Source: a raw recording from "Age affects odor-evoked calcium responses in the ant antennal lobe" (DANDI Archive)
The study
The authors image odour-evoked calcium signals in the antennal lobe of living clonal raider ants (Ooceraea biroi, clonal line B) and compare workers about two weeks old (nurse-like) with workers about two months old (forager-like). Ants receive one of five general odorants, one of two alarm pheromones (3% or 48%), or paraffin oil solvent.

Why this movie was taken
It is one of many recordings in that collection, not chosen for what it shows. A 61-day-old worker is given 3% 3-hexanone, a general odorant, triggered from 2.4 to 7.4 s. GCaMP6s in Orco-positive olfactory sensory neurons reports calcium in their axons in the glomeruli. Two-photon, right antennal lobe; up is lateral, right anterior. Top row: mean of 4 planes 25-70 µm deep; bottom: 4 planes 85-130 µm deep; other depths are missed. Left: fluorescence, contrast set separately per row. Right: dF/F against the first 3 volumes (dark grey no change, brighter a rise, black a fall). 40 volumes, 1.21 s apart, 0 to 47.18 s; 0.385 µm per pixel. Planes are aligned in x and y only, so depth shifts can cause flicker or mottling; bleaching is uncorrected.

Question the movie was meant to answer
Does calcium in the glomeruli change around the odour, and if so where, when and for how long?

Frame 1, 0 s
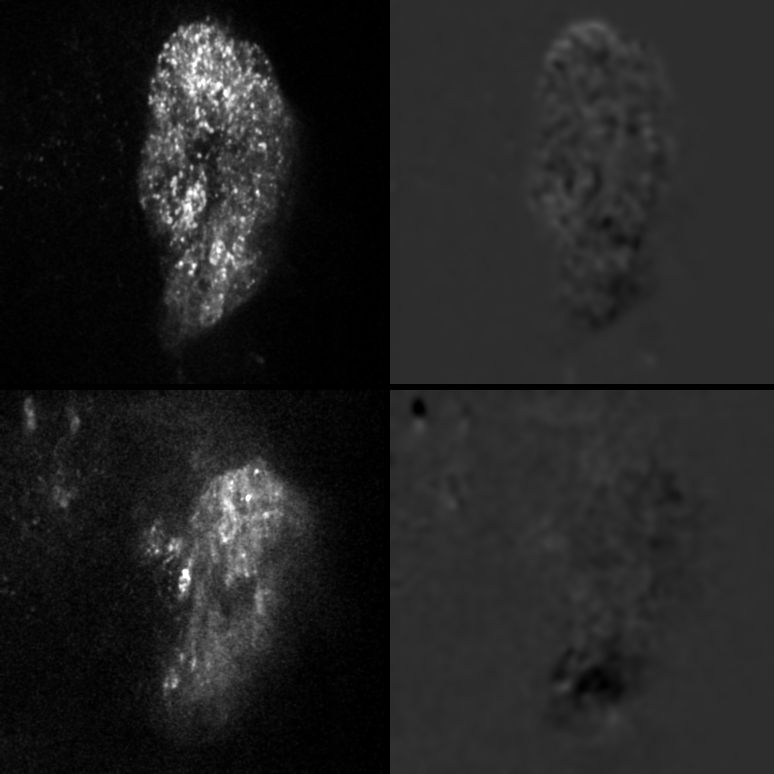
The Orco-positive olfactory sensory neurons are at rest here, because the odour is not triggered until 2.4 s. Their cell bodies sit in the antenna and only their axons reach this antennal lobe. In other work, each neuron typically uses one odorant receptor paired with the co-receptor Orco as a ligand-gated cation channel, and neurons sharing a receptor converge on one glomerulus, of which this ant has about 500. Odour binding drives spikes that open calcium channels in the axon terminals, releasing transmitter onto projection neurons and local interneurons. GCaMP6s reports that presynaptic calcium, so 3-hexanone should appear as a map of the glomeruli whose receptors it engages.

Resting GCaMP6s fluorescence outlines the shallow lobe as densely packed, speckled axon terminals, while the deeper planes show streaks that are probably axon bundles running between glomeruli. This baseline brightness reflects sensor amount and axon density as well as calcium, so brighter patches are not necessarily more active.

The dF/F is mostly flat mottling. The medial end of the deep lobe is dark, meaning lower than its three-volume average; with no odour yet, a depth shift or spontaneous fluctuation is likelier than inhibition. The third baseline volume falls at odour trigger, so it could include the earliest response.

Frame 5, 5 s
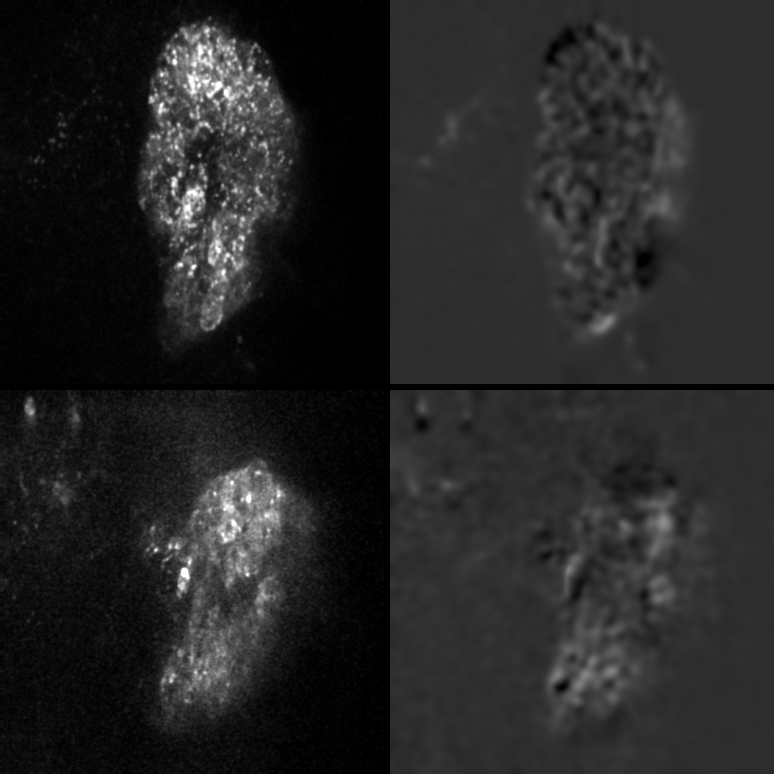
Sensory axons on the anterior side of the deep lobe take up calcium, about 2.4 s after the odour trigger, while the brain also shifts in depth. Two patches there, one rounded like a glomerulus, rise from slightly below baseline at 4 s to about 25-30% above it at 5 s. In a second 3-hexanone trial on this ant the same two sites begin to brighten in this same volume, and in an ethanol trial they stay near baseline, so this is probably response onset. The lag could include odour travel time.

Movement accounts for much of the rest. The shallow lobe gains a notch and loses signal at its anteromedial edge while brightening farther lateral along the anterior margin and at the medial tip. A shallow notch also opens by now in the ethanol trial, so it is not specific to this odour. Deep streaks give way to speckled terminals, and bright-dark pairs flank structures both in and outside the lobe; muscle or haemolymph pumping may drive this. The deep medial end brightens too, but it has already swung dark and bright since 0 s, supporting the earlier depth-shift reading.

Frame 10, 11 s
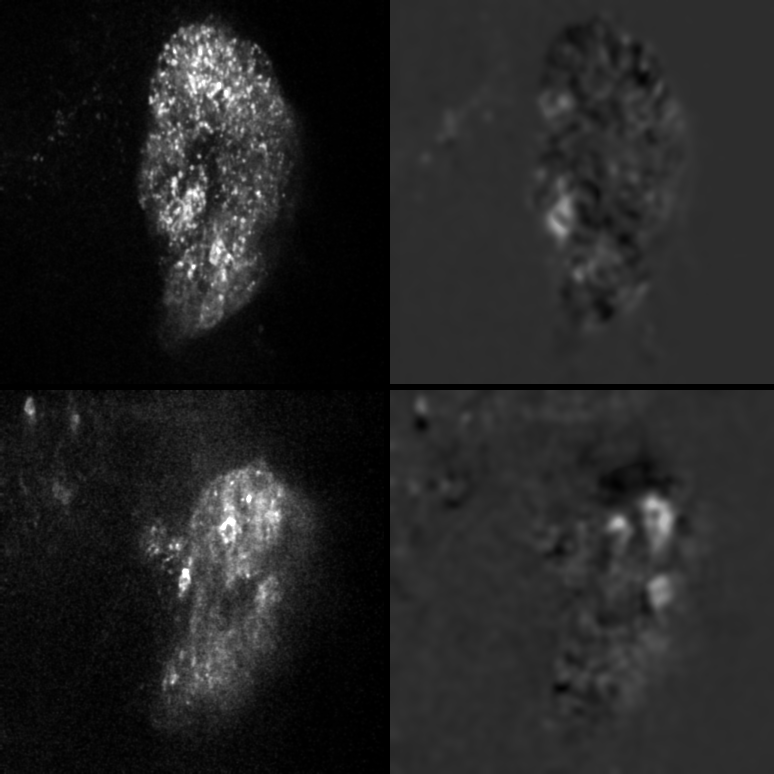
The sensory axons are now giving a sparse, sustained calcium response, most likely because 3-hexanone engages only a few of this ant's receptor types. In the deep lobe, the lateral of the two anterior patches reaches 50-58% above baseline from 6 s and forms a bright rim round a darker core by 8 s. The medial one varies between about 20 and 40%, and a smaller third one just posterior to the lateral patch climbs past 40% by 7 s; all three remain bright at 11 s.

In the shallow lobe, a compact patch on the posterior side jumps up within one volume at 6 s and persists, and a faint one farther lateral reaches about 15%. The compact patch is the less secure: in the repeat 3-hexanone trial its site is only mottled, whereas a spot near the faint one brightens again. The compact patch could therefore be terminals moved into focus.

The shallow notch fades, returns at 10 s and fades again, while the bright medial tip weakens clearly only at 11 s. The deep patches hold their places throughout, which movement alone would not do.

The deep signal outlasts the 7.4 s trigger end by over 3 s without clear decay. Lingering odour, continued firing and slow GCaMP6s decay could all contribute. The dark lateral tip of the deep lobe deepens, but its position at the edge favours tissue displacement over inhibition.

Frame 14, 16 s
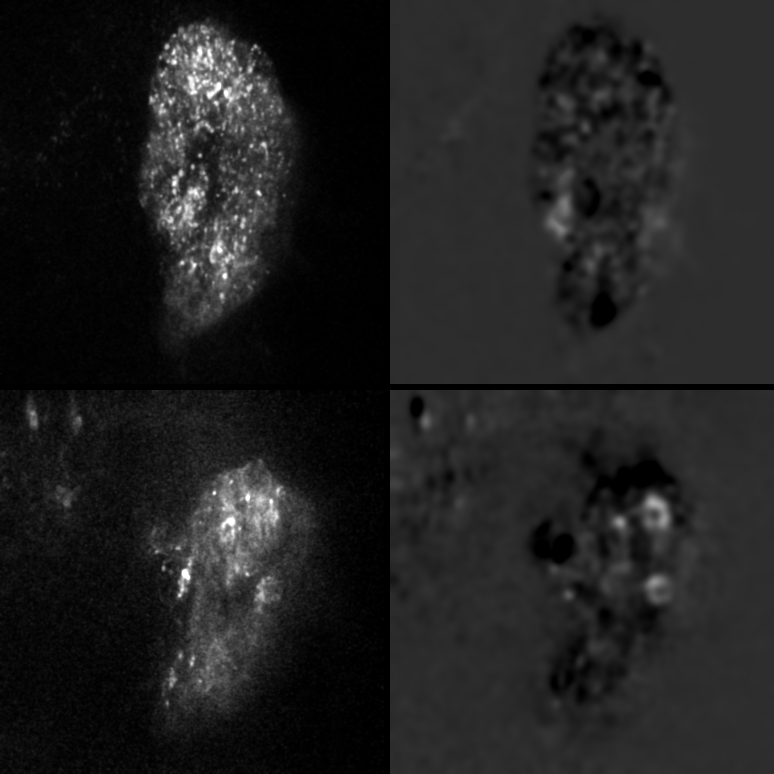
The same few sets of sensory axon terminals still hold raised calcium 8-9 s after the trigger ended, but the response is now clearly fading. By 16 s the lateral anterior patch has fallen from nearly 60% to about 36% above baseline, its small posterior neighbour from over 50% to about 29%, and the medial patch to about 19%, all without moving. The shallow posterior patch also weakens, and its faint lateral companion is lost in mottling. GCaMP6s usually decays within a few seconds, so sensor lag alone explains this poorly; lingering odour or continued firing is likelier.

The medial deep patch now has a brighter rim than core, and the lateral one still does. In honeybees, sensory terminals concentrate in a glomerulus's outer layer, so these may be glomerular outlines, although focus could contribute.

Darkening of the deep lateral tip, the shallow medial tip and a cluster outside the deep lobe is probably tissue movement: distant structures reverse their bright-dark pairs by 16 s. Weak presynaptic inhibition or bleaching within the lobe cannot be excluded.

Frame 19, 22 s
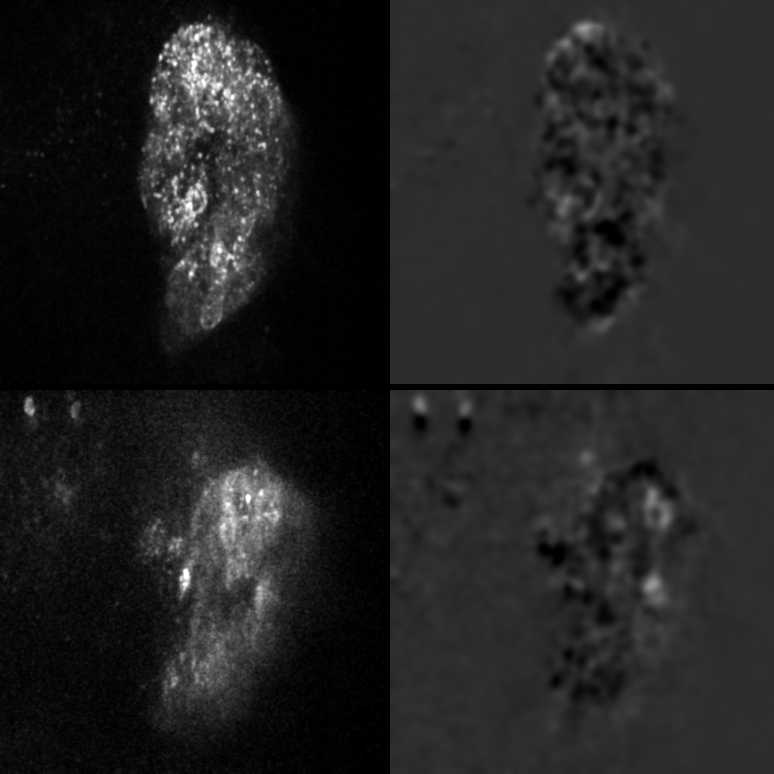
The calcium response is now retreating unevenly, about 15 s after the trigger ended. The sensory terminals in the two deep anterior patches still hold raised calcium, at roughly 20-25% above baseline by 22 s, though the medial one dips to about 9% a volume earlier. The small patch posterior to the lateral one sinks almost into the background by 19-22 s, and the shallow posterior patch stays visible to 21 s before mostly merging with mottling. Strongly driven terminals could stay above baseline longest as lingering odour clears or receptor neurons keep firing, but changing focus prevents a clean comparison of decay rates.

The lateral anterior patch keeps the bright rim and darker core it has had since about 8 s, which fits terminals forming a glomerular shell. The medial patch loses its rim by 18 s, so its shape was at least partly focus-dependent. Hollow outlines, probably glomeruli, also come into view in the shallow fluorescence.

The dark deep lateral tip and the dark spot at the shallow medial tip recover partly, while the cluster outside the lobe regains little. Bleaching would not reverse like this, and the recovery favours tissue drifting back toward its baseline depth over inhibition. The lateral patch fades while the tip recovers, so the two do not simply mirror one another as a single depth shift would make them.

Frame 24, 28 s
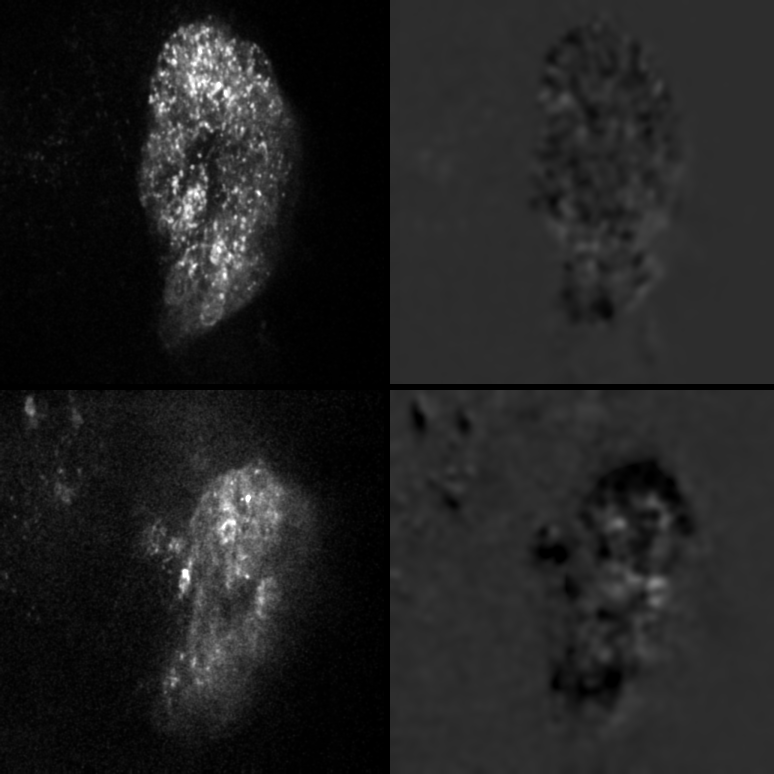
The sensory terminals in the two deep anterior patches hold a weakened calcium rise until 27 s, nearly 20 s after the trigger ended. Both patches dim at 25 s and partly recover at 27 s while keeping their places, so this is not a smooth decay. Lingering odour or continued receptor-neuron firing remains the likeliest support, but focus changes make the size of the remaining rise uncertain.

The shallow posterior patch brightens again at 23-24 s, fades from 25 s and is lost by 28 s. Such a return without a new odour pulse suggests that refocusing contributes to it.

At 28 s the brain probably shifts in depth within one volume. The deep lateral tip and medial end darken, the lateral patch fragments and drops from about 22% to near baseline, while the small patch posterior to it brightens and mottled brightening spreads through mid-lobe. Distant structures lose their bright-dark pairing. Deep fluorescence also sharpens into a ring, probably a glomerular outline, while the dark shallow medial tip largely recovers. This mixture argues against a new odour response or lobe-wide inhibition.

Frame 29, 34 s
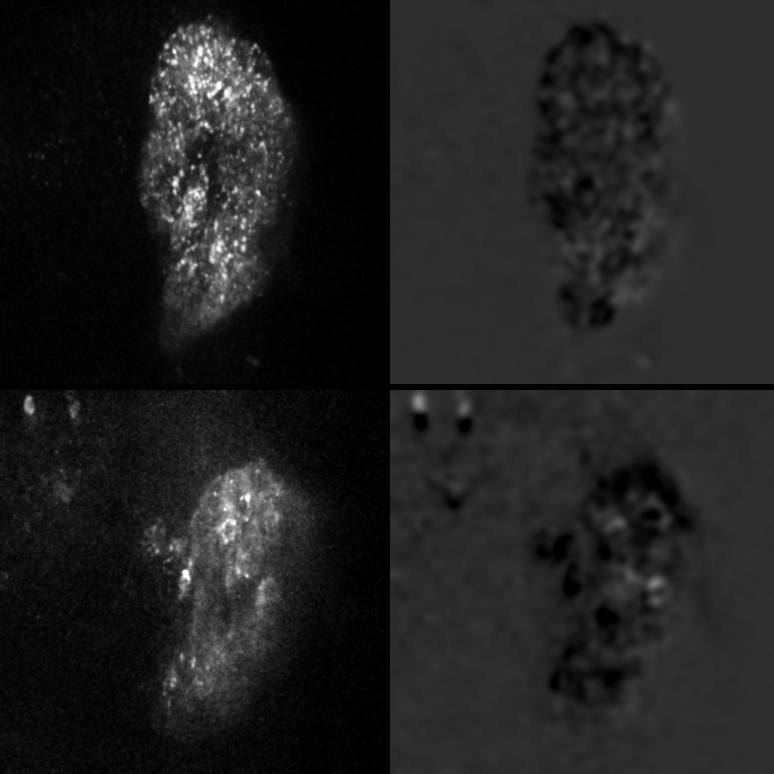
The sensory terminals at the medial anterior patch and at the small posterior patch read brighter again at 29 s, but without new odour this is more likely a depth shift than renewed calcium entry. Both climb to nearly 30% above baseline from 11-13% two volumes earlier, just as the deep lateral tip darkens and the lateral patch collapses, and neither revives at this time in the repeat 3-hexanone trial. A small remaining calcium rise may still lie beneath. The medial patch then weakens and regains a rim and darker core, falling to about 9% by 34 s without leaving its place. The lateral patch is reduced to a broken rim around a dark core, near baseline on average and below it by 34 s. Its small posterior neighbour weakens clearly only at 34 s.

Brightening across the medial half of the deep lobe at 29 s is gone by 31 s, and a bright line along the shallow anteromedial edge lasts only one volume, at 30 s. Bright-dark pairs on distant structures return at 30 s and stay, so the tissue has probably settled in a new position. Compact dark spots mid-lobe fit this displacement better than inhibition. The shallow posterior patch remains lost.

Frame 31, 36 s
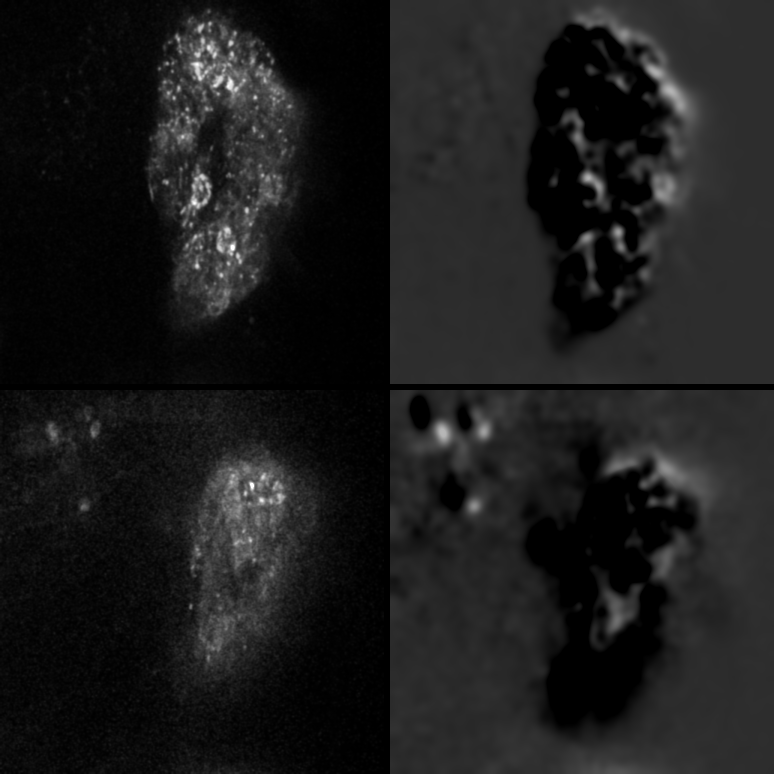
The brain makes an abrupt, large movement between 35 and 36 s, so dF/F no longer compares the same sensory terminals with their own baseline. Resting fluorescence changes in both depth ranges: ring-shaped glomerular outlines appear in the shallow lobe, the deep medial end dims, and the cluster posterior to the deep lobe vanishes. Distant structures jump anteriorly and medially, reversing their bright-dark pairs, while the lobe edge moves anteriorly and laterally. This uneven shift suggests tilting or deformation plus a depth change, perhaps from muscle contraction; the shallow planes may now sample deeper tissue.

The near-total darkening is therefore unlikely to be inhibition, and the bright anterior rims and mid-lobe patches unlikely to be a new odour response. Just before the jump, at 35 s, the medial deep patch had shrunk to a faint remnant and the small posterior neighbour of the lateral patch was barely visible. The calcium response was probably near its end, but its offset cannot be timed from here.

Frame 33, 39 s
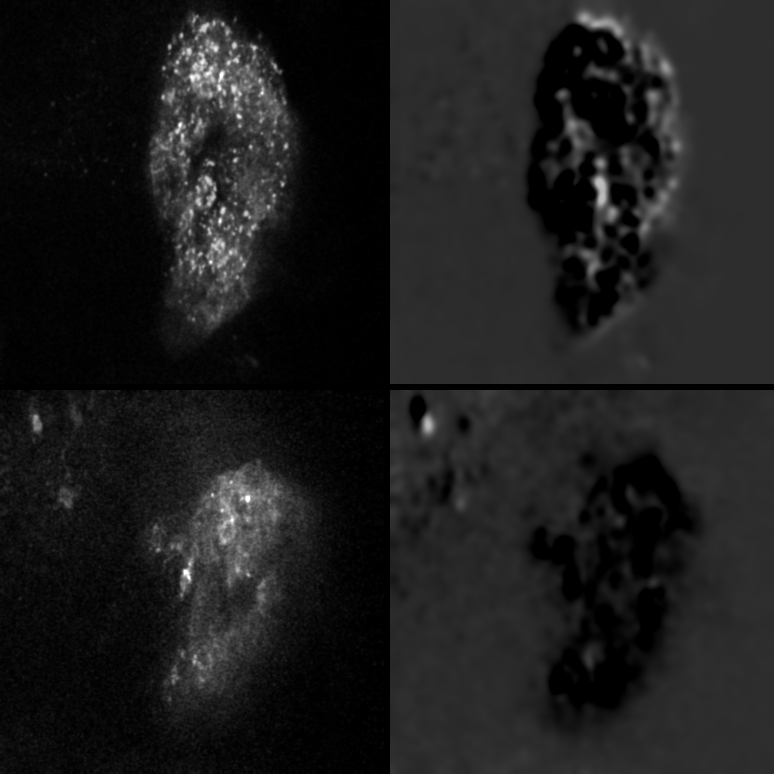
The brain stays displaced through 38 s and then partly springs back within one volume, which supports the earlier view that movement, not inhibition, darkened the lobe. At 39 s the distant structures have shifted back toward their baseline positions, so their bright-dark pairs shrink or fade. The cluster posterior to the deep lobe reappears, and the deep medial end regains fluorescence. A relaxing muscle contraction could do this, though no muscle is visible here.

The return is incomplete: sensory terminals in both depth ranges still read mostly below baseline, probably because they remain offset in depth. The deep anterior rim and mid-lobe patches vanish with the rebound, so they were almost certainly displaced tissue. A shallow ring, probably a glomerular outline, is lost at 38 s and returns at 39 s; the bright streak beside it is therefore weak evidence for calcium.

Neither deep anterior odour patch is recognisable at 39 s, but the offset could hide a small remaining rise.

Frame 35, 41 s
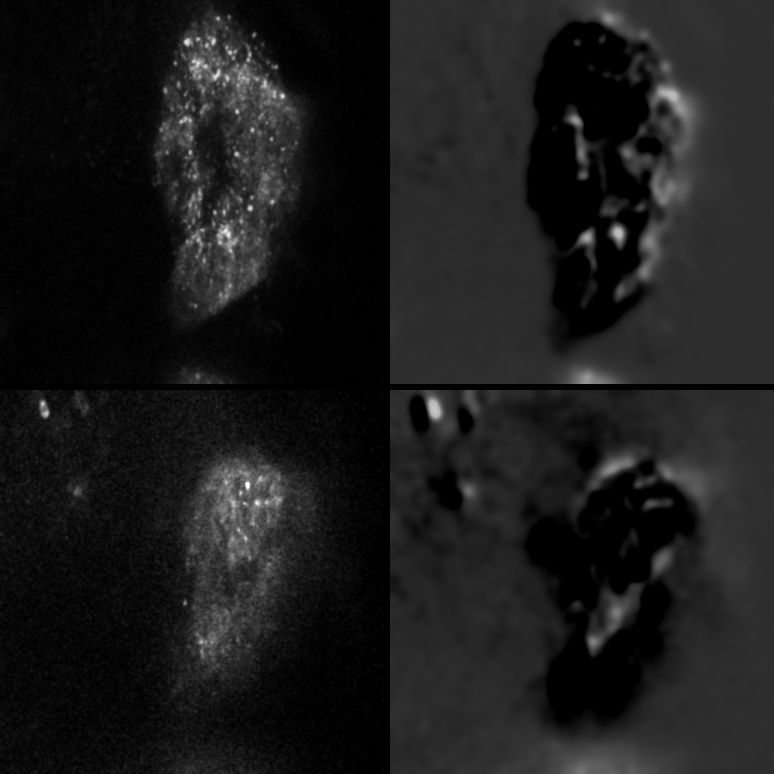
The sensory terminals briefly return to a readable position before the brain lurches again. At 40 s the shallow lobe is almost back to baseline, with only weak mottling, so its earlier darkening was displacement rather than inhibition or strong bleaching. The shallow posterior odour patch does not reappear, which suggests that its calcium response really is over. The deep terminals stay mostly below baseline, so an end to the response there still cannot be confirmed.

At 41 s the distant structures jump anteriorly, the cluster posterior to the deep lobe vanishes again, and both depth ranges darken. The bright anterior margin and patches within the lobe arise in the same volume, so they are unlikely to be a new odour response. The shallow lobe's medial tip retracts laterally as new signal enters from beyond it at both depths, possibly from the opposite antennal lobe. Repeated muscle contraction in the live ant is the likeliest cause, although no muscle is visible.

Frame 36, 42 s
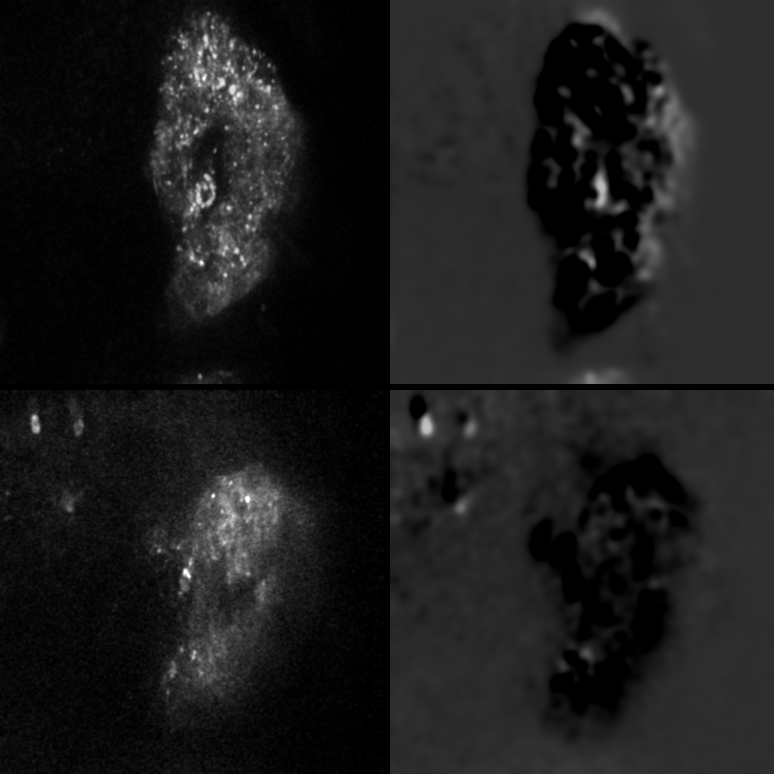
The brain partly springs back from its second lurch but does not reach its starting position, so the sensory terminals still cannot be compared with their own baseline. Distant structures move posteriorly and medially within one volume, leaving them offset medially instead of anteriorly. The cluster posterior to the deep lobe reappears, the medial end regains some signal, and the deep anterolateral rim and mid-lobe patches vanish, so those patches were probably displaced tissue.

The shallow lobe again shows a ring beside its dark core, probably the glomerular outline seen at 39 s. The bright dF/F streak coincides with it, so refocused terminals explain it better than new calcium entry. This resemblance to the earlier rebound fits repeated contraction and relaxation, though no muscle is visible.

Signal beyond the medial tip persists only in the shallow planes, which suggests uneven recoil. No deep odour patch is recognisable, but the widespread darkening could hide a small residual response.

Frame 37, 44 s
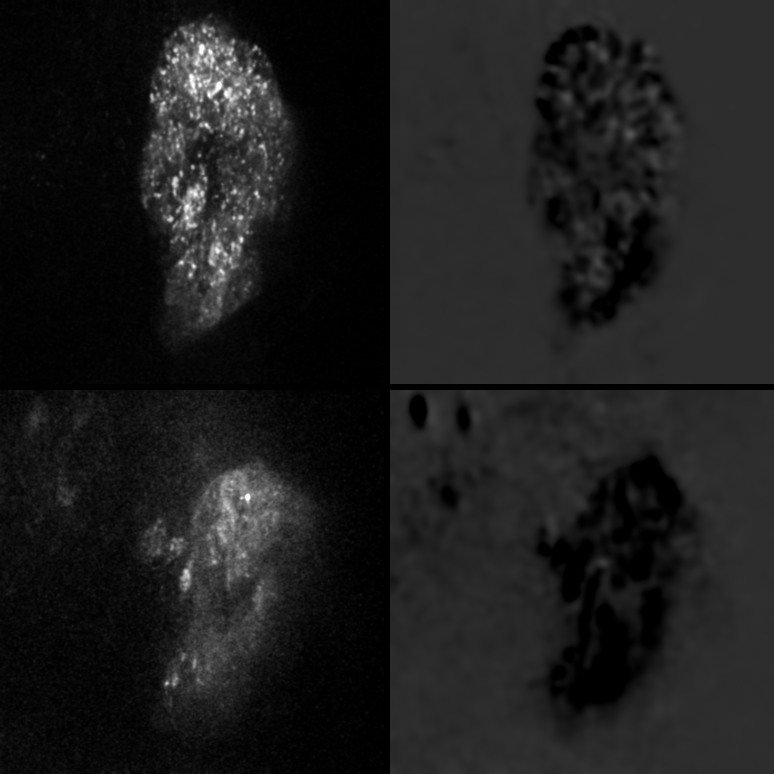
The shallow part of the lobe springs most of the way back within one volume, while the deep part stays about a quarter below its baseline, so the brain is recovering unevenly from its second lurch. The shallow sensory terminals return to mottling about 13% below baseline, up from 37% below at 42 s, and the ring, its bright dF/F streak and the signal beyond the medial tip all vanish. Most of the darkening at 42 s was therefore displacement, not inhibition or bleaching, although either bleaching or residual offset could explain the small shortfall. The dark band left along the anteromedial edge, where a notch opened at 5 s, is probably residual tilt. No shallow odour patch reappears, again suggesting that response is over.

In the deep planes, the distant structures dim and leave dark spots without bright partners, so they have probably moved out in depth rather than sideways. Streaks, probably axon bundles, replace some speckled terminals, while the medial end stays as dim as before. Tissue deformation could separate the two depths, as could movement between their acquisition within a volume. The end of the deep response remains unreadable.

